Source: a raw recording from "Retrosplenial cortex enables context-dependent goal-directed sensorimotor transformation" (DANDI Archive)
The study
Thirsty head-fixed mice learn to lick for water within 1 s of a 3 ms deflection of one whisker, but only during one of two background noises, which alternate every 20 trials. Licking after a 10 ms tone is always rewarded. The authors ask how context changes cortical activity from sensation to movement.

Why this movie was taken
One of many sessions imaging the left dorsal cortex through the cleared skull, in calcium-indicator mice and calcium-insensitive controls. This is awake female mouse PB186 with jRGECO1a (mouse line inferred): brighter means more neuronal population calcium, though blood volume also alters brightness. Single cells are not resolved. One dF/F panel, each pixel's 25th percentile in the clip subtracted; black -2.4%, white +13.5%. No haemodynamic, motion or bleaching correction was applied for this clip. Anterior right, lateral up, midline along the bottom; the top right corner is outside the brain and can flicker. 200 frames, 0-29.85 s, 0.15 s apart, each averaging 15 raw frames, so faster events blur. Pink noise (whisker not rewarded): whisker deflections at 2.9 and 13.9 s, no-stimulus trial at 28.2 s; no lick response in any. Other movements are not listed. Approximate atlas positions (x from left, y from top, %): whisker S1 (36,42), whisker S2 (34,26), whisker M1/M2 (70,81), retrosplenial (43,90).

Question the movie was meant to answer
Does cortical fluorescence change around the whisker deflections and at other times in this context, and if so where, when and for how long?

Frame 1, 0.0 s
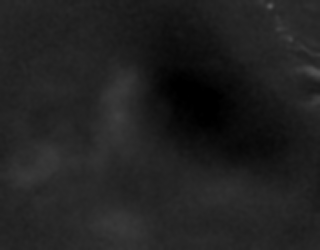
The left dorsal cortex of an awake mouse is filmed as a sheet of connected areas, with jRGECO1a reporting calcium that enters neurons as they fire, summed over many cell bodies and neurites. A deflected whisker normally excites trigeminal afferents, then brainstem and thalamus, then whisker S1 and S2, which send projections to whisker motor cortex. In mice that know this task, further spread through frontal and tongue-jaw motor areas would accompany the decision to lick. Here pink noise signals that the whisker earns nothing, so the clip probes how far activity travels when no lick follows, against whatever the cortex does on its own.

The cortex is now in a quiet, uneven state 2.9 s before the first deflection. Most areas lie near their low reference level, while whisker S1, extending toward S2, a posterior patch probably in visual cortex, and retrosplenial cortex are only about 1% higher. Anterolateral cortex, probably the forelimb and orofacial sensorimotor territory, is below its own 25th percentile. That suggests low population activity there, perhaps because the mouse is holding its mouth and forelimbs still, but greater blood volume absorbing light could also darken it, and one frame cannot separate the two.

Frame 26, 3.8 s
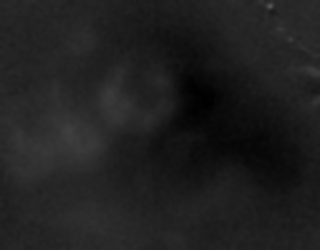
Whisker S1 responds briefly to the unrewarded deflection at 2.9 s, on top of somatosensory cortex that was already bursting. At 3.0 s a small focus at the whisker S1 position climbs from about -0.6% to nearly 3%, then returns to about 0.5% one frame later. This fits a thalamocortical volley, and the same spot brightens after a deflection in another session of this mouse. A second patch anterior to whisker S1 reaches about 4%, and cortex near whisker M1/M2 reaches about 2% until 3.5 s, which suits relay to motor cortex even though no lick followed. The order of the sites is not resolved.

Only the small focus is a good candidate for a stimulus response, because the anterior territory fired to 5-6% at 0.8, 1.7, 2.4 and 2.7 s, twice with a faint frontal partner, before any stimulus. Those bursts are probably spontaneous or driven by self-generated facial movement. Anterolateral cortex sinks again by 3.6 s. In a delayed whisker task a deflection suppressed orofacial cortex (PMC8285666), but here an equally deep low occurred at 2.6 s, so the stimulus is not needed for it. By 3.8 s only a weak sensory rim remains.

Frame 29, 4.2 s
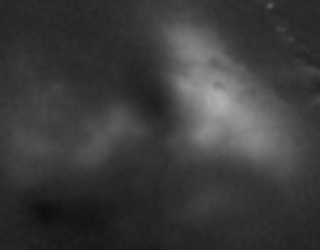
Anterolateral sensorimotor cortex has switched from its low state into strong population firing, the largest event so far. jRGECO1a there climbs from about -2% to a peak near +8% in under half a second: a faint band at 3.9 s becomes a broad strip from lateral to frontal cortex by 4.1 s. A medial focus, perhaps forelimb cortex, is prominent first, then dims slightly as the centre of the strip keeps rising.

Starting about 1 s after the deflection, this is late for the first sensory volley, and whisker S1 barely joins in; its anterior neighbour remains low. The location suggests orofacial or forelimb movement, with motor drive and sensory feedback combined, but movement was not recorded here, so spontaneous activation remains possible. The speed and size favour calcium over blood volume, supporting the neuronal reading of the earlier swings. Meanwhile a weak ridge posteromedial to whisker S1 rises and posterior medial cortex, probably retrosplenial, dips, so the change is regional rather than global arousal.

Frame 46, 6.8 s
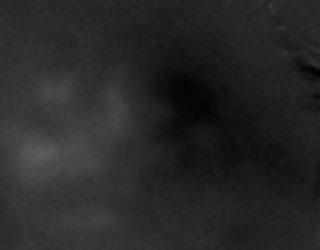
Anterolateral sensorimotor cortex sustains its activity for over 2 s, then drops back to its low state. Its jRGECO1a signal eases from about 7-8% to 5% by 5.1 s and roughly 3% by 5.4 s, lingers there with a modest medial and frontal revival at 6.3 s, then goes out in flickers: near reference at 6.5 s, about 2% at 6.6 s and about -2% at 6.8 s. Such persistence outlasts a single sensory volley and suits a movement bout or recurrent spontaneous activity. The stuttering end probably means firing stopped, resumed and stopped again, with delayed blood inflow perhaps deepening the low.

Whisker S1 and its anterior neighbour, previously left out, join at 4.4-4.5 s, reach about 4-6%, and fade by 5.0 s. The neighbour then reactivates from 5.3 s, narrowing by 5.9 s to a compact focus of over 4%, perhaps self-generated facial or whisker input. With no listed deflection then, this further weakens attribution of the anterior patch at 3.0 s to the stimulus. Medial posterior cortex, probably retrosplenial, rises briefly as the strip wanes at 5.4 s; by 6.8 s, only posterior areas stay mildly raised.

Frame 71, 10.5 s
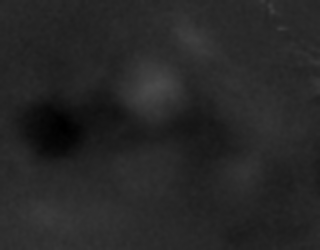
With no listed stimulus, the cortex keeps producing strong, brief bursts, so its ongoing activity exceeds anything seen just after the deflection. At 7.2 s the territory anterior to whisker S1 (about 7%) and anterolateral sensorimotor cortex (4-5%) fire together, leaving the low state within 0.15 s and nearly matching the 8% event. The sensory territory fires again at 8.3-8.4 s (nearly 4%), 8.7 s (nearly 3%) and weakly at 10.5 s, which suggests a recurrently active somatosensory area, perhaps driven by face or whisker movement.

At 9.2-9.3 s whisker S1 and cortex behind it fall to about -2% while anterolateral cortex stays raised. Most of the field then lifts by 1-2% at 9.5 s, and at 9.6 s medial cortex, probably trunk and hindlimb areas, peaks near 5% with retrosplenial cortex near 2%. The area beyond the brain's edge flickers at the same moment, so a small body movement is likely, and brain motion or blood may add to the lift. The medial patch is down to about 1% by 9.9 s. From 10.4 s a new low of about -2% lies in posterior cortex, probably visual, perhaps from local inhibition or lost drive.

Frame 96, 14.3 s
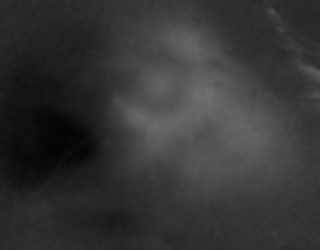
The cortex is alternating quickly between activity states without any listed stimulus, so the second deflection, at 13.9 s, lands on an already active network. Anterolateral sensorimotor cortex fires at 11.1 s (about 6%) as posterior, probably visual, cortex sits at the display floor, and both are active together at 11.9 s (4-5%). The territory anterior to whisker S1 then fires to 8-9% at 12.0-12.3 s, with whisker S1 near 5% and weaker retrosplenial and medial frontal activity, while anterolateral cortex dips. Self-generated whisking or another facial movement could cause this. By 13.1 s that focus is below reference and the anterolateral strip is back, reaching 5-6% at 13.7 s and nearly silent at 13.8 s.

At 14.0 s, just after the deflection, whisker S1 shows a small focus of about 1.4% at the same site as the focus of 3.0 s, and it has largely merged into its surroundings by 14.1 s. Two foci in one place, each following a deflection at once, probably are the whisker-evoked response, weak beside the ongoing swings. Posterior cortex has meanwhile dropped to the floor, and the strip refires to about 5% at 14.1 s. At 14.3 s cortex bordering whisker S1 is raised 3-4%, with no clear cause.

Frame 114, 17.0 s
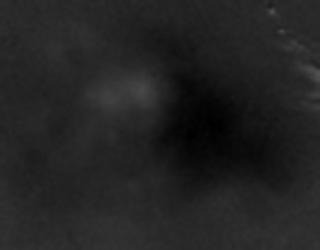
Anterolateral sensorimotor cortex and the sensory territory anterior to whisker S1 take turns through the second unrewarded trial, before the anterolateral strip shuts off. The sensory territory fires to about 8% at 14.4 s and again to 7-8% at 14.9 s, about 0.5 and 1 s after the deflection, each time with a frontal patch near 3-4%, while whisker S1 stays within about 1% of reference. Both bursts are late for a first sensory volley and resemble the unprompted one at 12.0 s, so self-generated facial movement or spontaneous firing is likelier than a direct response.

The strip holds near 3-4% at 14.6-14.7 s and falls below reference at 15.0 s. It then pulses to 4-5% at 15.3, 15.6 and 16.2 s, the last with a strong medial focus, perhaps limb cortex, and is almost silent between pulses. Such on-off firing suits repeated orofacial or forelimb movement, or recurrent spontaneous activity. By 17.0 s it has sunk to about -2%, with firing probably stopped and blood inflow possibly deepening the low, while whisker S1 and its neighbour are raised 1-2%. Posterior cortex springs off the floor between 14.4 and 14.6 s, reaches about 2% by 15.0 s and dips again at 16.5 s.

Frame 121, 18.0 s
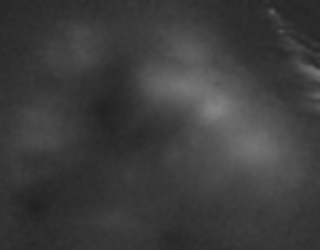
The territory anterior to whisker S1 fires in two bursts before anterolateral sensorimotor cortex takes over, repeating the order seen around 12-13 s. The first burst reaches about 5% at 17.1 s, extends weakly into whisker S1 and has a faint frontal partner near, but lateral to, whisker M1/M2. It is gone by 17.2 s, while anterolateral cortex sits at the display floor and only a small medial focus, perhaps limb cortex, is mildly active. The second burst reaches about 8% by 17.7-17.9 s with a frontal patch near 4%, and by 18.0 s it has given way to a strip peaking near 5-6%.

Paired sensory and frontal activity suits coupled somatosensory and motor areas, probably engaged by facial or whisker movement; over 3 s after the deflection, a direct response is implausible. The first burst loses nearly all of its 5% in 0.15 s. In jRGECO1a mice of one transgenic family, cells lose half their signal in about 0.11-0.18 s (PMC6181368), so indicator decay could explain much of this fall and motion or blood perhaps the rest. Whisker S1 stays near reference at 18.0 s, while posterior, probably visual, cortex is modestly raised.

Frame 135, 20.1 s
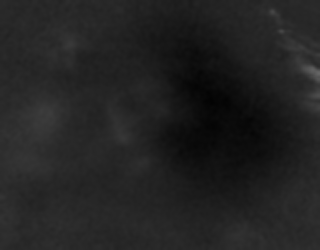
Anterolateral sensorimotor cortex stays active for nearly 2 s in pulses, then shuts down. Its jRGECO1a signal runs near 4-5% to 18.5 s, dips to 2% at 18.6 s, returns to about 5% at 18.9 s, falls just below reference at 19.2 s, revives to 3-4% at 19.4 s and, after weak flickers, reaches about -2% by 20.1 s, with the low spreading medially. Comparable lows followed activity at 2.6, 6.8, 12.5 and 17.0 s, which suggests a recurring way for this area to leave an active bout. Firing probably stops, but blood inflow or motion may deepen the fall.

The territory anterior to whisker S1 does not simply oppose the strip. It is below reference at 18.3 s and 19.1-19.4 s, yet fires with the strip at 18.5 s, where their border reaches nearly 6%, and weakly by itself at 19.7 s. Whisker S1 joins the low at 19.4 s, then rises to about 2% at 20.0 s before settling. Posterior, probably visual, cortex rises as an arc at 19.1 s, while a lateral patch, perhaps auditory cortex, fades by 19.8 s. More than 4 s after the deflection, this looks like ongoing activity or movement.

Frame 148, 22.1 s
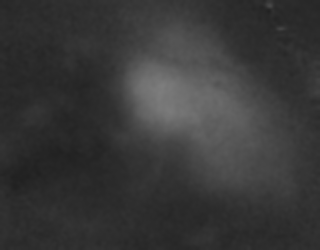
Anterolateral sensorimotor cortex leaves its low state within 0.15 s, together with the border of the sensory territory anterior to whisker S1. At 20.3 s the strip is already near 3% and the border about 4%, so neither area clearly leads. The sensory focus then separates, sharpening to about 5% at 20.7 s while the strip falls to near reference and medial cortex beside it, perhaps limb cortex, drops below it. By 21.0 s the roles have switched, with the strip at about 3-4% and posterior, probably visual, cortex near 2-3%. The quick exit from the low argues against blood inflow as its main cause, leaving paused firing or motion.

The strip is near or below reference at 21.2-21.3 s. The sensory territory fires alone at 21.6 s (about 4%), the strip alone at 21.9 s (about 4%), and both together at 22.1 s (about 5% and 4%). So the two areas can alternate in either order or be co-active, which fits a flexible series of facial and limb movements better than a fixed sensory-to-motor relay. Whisker S1 barely joins at 22.1 s, over 8 s after the deflection.

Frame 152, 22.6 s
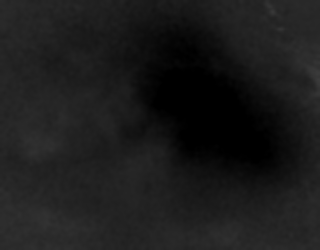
Anterolateral sensorimotor cortex and the sensory territory anterior to whisker S1 end their joint bout in two steps. Within 0.15 s the strip falls from 3-4% to near reference and the sensory focus from about 5% to 2%. The focus shrinks to under 1% by 22.4 s. A faint frontal patch, lateral to whisker M1/M2, appears at 22.5 s, about 1% and gone one frame later. Anterolateral cortex then plunges to the display floor by 22.6 s, taking in the front of the sensory territory, so its true depth is hidden.

This is the most extensive of the many lows this area has shown, and it again follows activity, which supports a recurring end to active bouts. Calcium clearance should slow near baseline, so the second drop suggests something more: residual firing silenced, perhaps by inhibition or lost thalamic drive, or uncorrected motion. Blood inflow may contribute, but rarely acts this abruptly. Whisker S1 and posterior cortex stay near reference, so the shutdown is regional. No deflection occurred nearby.

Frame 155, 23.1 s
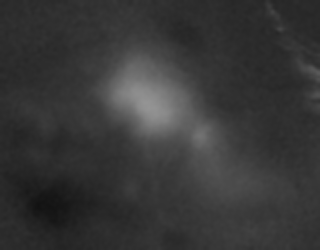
The sensory territory anterior to whisker S1 restarts while anterolateral sensorimotor cortex is still silent, so it leads here, as it did at 17.7 s but not at 20.3 or 21.9 s. By 22.8 s its jRGECO1a signal reaches about 3%, partly over ground at the display floor one frame earlier, and at 22.9 s it holds there with its centre nearer whisker S1. By 23.1 s it expands to about 6-7% and takes in part of whisker S1. A small focus, perhaps limb or orofacial cortex, reaches about 5%, and a diffuse frontal patch near whisker M1/M2 about 2%.

This pattern suits linked sensory and motor areas engaged by self-generated whisking or facial movement; the last deflection was 9 s ago. Most of the strip climbs from the floor only to near reference within 0.15 s, so it has been released but not yet strongly activated. That speed favours resumed firing or motion over blood outflow. Posterior medial cortex, probably visual or retrosplenial, drops to about -1%, so the burst is not global arousal.

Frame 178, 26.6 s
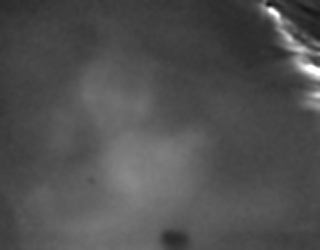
Activity passes from the sensory territory to anterolateral sensorimotor cortex, then to medial cortex, as the whole field rises. The burst collapses to near reference at 23.3 s, with anterolateral cortex about -1%, and the sensory territory fires again at 23.4 s, to nearly 8%, with a frontal patch above 2%. As this fades by 23.7 s, the strip climbs from about 2% to 5-6% at 24.2 s, sags to 1% at 24.5 s and returns to about 5% by 25.2 s. A small spot on its medial edge, perhaps forelimb cortex, joins at 24.3 s. By 26.0 s the strip is near 1% without a plunge to the display floor, so a plunge is not an obligatory end to a bout.

At 26.6 s medial cortex, probably trunk and limb areas, reaches 5-6%, and whisker S1 and S2 about 3-4%, nearly 13 s after the deflection. Most other cortex sits near 2%, a larger version of the brief rise at 9.5-9.6 s. The area beyond the brain's edge brightens abruptly in the same frame, more than ever before, so a whole-body movement with arousal is likely. Brain motion or stray light could add to the overall lift, so the regional peaks are safer evidence.

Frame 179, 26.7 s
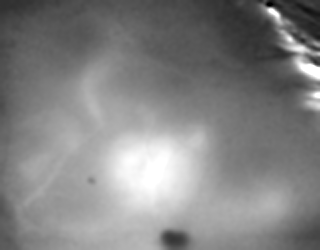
Medial sensorimotor cortex, probably hindlimb and trunk areas, fires far more strongly than in any earlier bout. In 0.15 s its jRGECO1a signal climbs from about 5% to the display ceiling of 13.5%, so its true peak is hidden. A medial frontal patch anterior to whisker M1/M2 reaches about 8-9%, consistent with motor drive joining limb and trunk feedback. The likely cause is a large postural movement or struggle, since the area beyond the brain's edge also shifts, although movement was not recorded; the last deflection was almost 13 s ago.

Most posterior cortex also rises to about 6-7%, and an arc beside whisker S1 to about 8-9%, while anterolateral cortex, the site of many earlier bouts, reaches only about 5%. Arousal-related neuromodulation could lift the network this widely, strengthening the earlier whole-body suggestion. Blood or brain motion probably adds to it, since a thin, vessel-like line brightens across posterior cortex, and vessels brighten in the same way in a calcium-insensitive control mouse. Neither easily explains so strong and local a medial peak.

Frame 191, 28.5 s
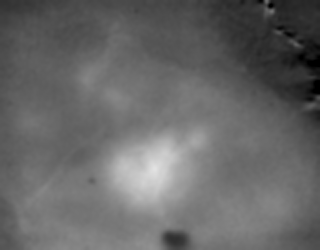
Medial sensorimotor cortex, probably hindlimb and trunk areas, stays strongly active for almost 2 s, so this is a sustained state and not a single volley. Its jRGECO1a signal spreads widest at the display ceiling at 26.9 s, when the whole field also peaks near 8%, and reaches briefly toward the territory anterior to whisker S1. It then wanes, partly revives at 28.1-28.2 s, and shrinks to a peak near 11-12% by 28.5 s. An anterolateral extension, perhaps forelimb cortex, persists, while the frontal patch fades from about 11% to 5-6%. Continued limb and trunk feedback during a struggle or postural movement fits best. Arriving blood would normally darken the patch, so it may hasten the decline but cannot easily explain the brightness.

Whisker S1 falls from 8-9% to 5-6% by 27.5 s and rebounds to 8-9% at 28.2 s with a neighbouring posterolateral patch, then weakens. The rebound had begun by 28.1 s, before the no-stimulus trial, so whisker cortex activates here without a deflection, probably through self-generated whisking or arousal. The area beyond the brain's edge flares with it, which supports movement. Most other cortex settles toward 4-5% by 28.5 s.

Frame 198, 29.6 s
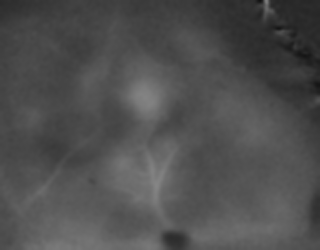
Medial sensorimotor cortex revives once more, then its nearly 3 s bout collapses and the sensory territory anterior to whisker S1 takes over. The medial patch and its probable forelimb extension brighten to near the display ceiling at 28.8 s, then fall steadily to about 5% by 29.6 s, while most other cortex settles to about 2-3%. This suggests the movement or arousal is ending. A lateral patch posterior to whisker S2, perhaps auditory cortex, rises to over 5% at 29.0 s. The sensory focus emerges from 29.3 s and reaches about 5-6%, over 1 s after the no-stimulus trial, so it again needs no deflection.

A forked vessel, its branches joining toward the midline, more than doubles its contrast by 28.8 s, while the medial tissue is still bright, and stands out as the tissue dims. It is probably a vein carrying better-oxygenated blood, which absorbs less light, about 2 s after firing surged. Similar branching vessels brighten in a calcium-insensitive control mouse, so calcium is not needed, though brain motion could also draw them. Blood inflow may speed the tissue's dimming. The posterior line weakens but persists, so motion alone may not explain it.

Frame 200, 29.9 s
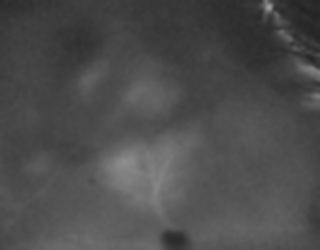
Medial sensorimotor cortex, probably hindlimb and trunk areas, fires again as the sensory territory anterior to whisker S1 wanes. Within 0.15 s its jRGECO1a signal rises from about 4% to 6%, strongest posteriorly with a probable forelimb extension, and it largely holds through 29.9 s while the sensory focus drops from 5-6% to about 4%. This corrects my suggestion at 29.6 s that the movement or arousal was ending. The surge is regional, since anterolateral cortex eases to about 2%, and a small patch posterolateral to whisker S1 reaches about 4%. Renewed limb movement with self-generated whisker or facial input is likely.

The posterior vessel line, already weakening, nearly vanishes, which argues against a lasting brain shift but fits either motion or blood returning to its earlier state. The medial fork loses contrast, partly because its surrounding tissue brightens.

Over the clip, each unrewarded deflection is followed at once by a small, brief focus in whisker S1, about 3% and 1.4%, probably evoked. Nothing larger can be tied to the stimuli, and the largest event came almost 13 s after the second.

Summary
The mouse's dorsal cortex behaves as linked sensory and motor areas that fire in brief bouts, often switching within 0.15-0.3 s, read from jRGECO1a but mixed with blood and possible motion signals. The territory anterior to whisker S1 bursts to 5-6% several times before the first deflection and later to 7-9% at 7.2, 12.0, 14.4, 14.9, 17.7 and 23.4 s. Anterolateral sensorimotor cortex fires to about 8% at 4.2 s, stays active for over 2 s, and returns in pulses of 4-6%, with repeated lows near or below -2%, for example at 2.6, 3.6, 17.0-17.4 and 22.6-22.9 s. Posterior cortex sometimes moves oppositely, so activity is mostly regional. After a brief medial rise at 9.6 s, most areas rise together from 26.6 s, and medial cortex, probably hindlimb and trunk, reaches the display ceiling at 26.7 s, stays active until about 29 s, then fires again by 29.7-29.9 s. The area beyond the brain's edge flickers with both medial events, so body movement is likely, although it was not recorded here.

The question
Yes, with limits. After each deflection a small focus appears at the same whisker S1 site: nearly 3% at 3.0 s and about 1.4% at 14.0 s, each largely gone within about 0.15-0.3 s. No other pair of moments with this spacing gives foci as distinct together, the same site brightens after deflections in another session of this mouse and in a second mouse, and a calcium-insensitive control lacks it. So it is probably whisker-evoked, though single spontaneous foci can be as distinct. Spread beyond whisker S1 is not established: the anterior and frontal patches at 3.0-3.5 s and the 7-8% bursts at 14.4 and 14.9 s resemble unprompted ones. Far larger changes come at other times: anterolaterally for 0.15 s to over 2 s, and medially for nearly 3 s from 26.6 s, including the no-stimulus trial. Two trials, unrecorded movement, 0.15 s averaging and no rewarded comparison in this clip limit the answer.

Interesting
1. The territory anterior to whisker S1 and anterolateral cortex alternate, but in no fixed order. The sensory site fires first around 17-18 and 23-24 s, both rise together at 7.2 and 20.3 s, and anterolateral cortex fires first at 21.9 s; across the clip before 26 s their lagged correlation is near zero. This could reflect variable sequences of facial and limb movement. Confidence is moderate; face and limb video and more trials would test it.

2. Anterolateral cortex repeatedly drops into abrupt lows, often but not always after activity, and can leave them within 0.15 s. Active silencing, lost thalamic drive, blood or motion could contribute; in a control mouse that licks for water, non-calcium light also changes near this edge. Confidence in a neuronal cause is low to moderate; electrophysiology and haemodynamic correction would separate these.

3. During the late medial bout, a forked vessel doubles in contrast by 28.8 s, perhaps a vein with better-oxygenated blood, and similar vessels brighten in the control. A dark midline spot deepens in proportion to the signal around it throughout the clip, so it is probably fixed, non-fluorescent material and says nothing about motion. Confidence is low for the vessel and fairly high for the spot; multiwavelength reflectance would test the former.

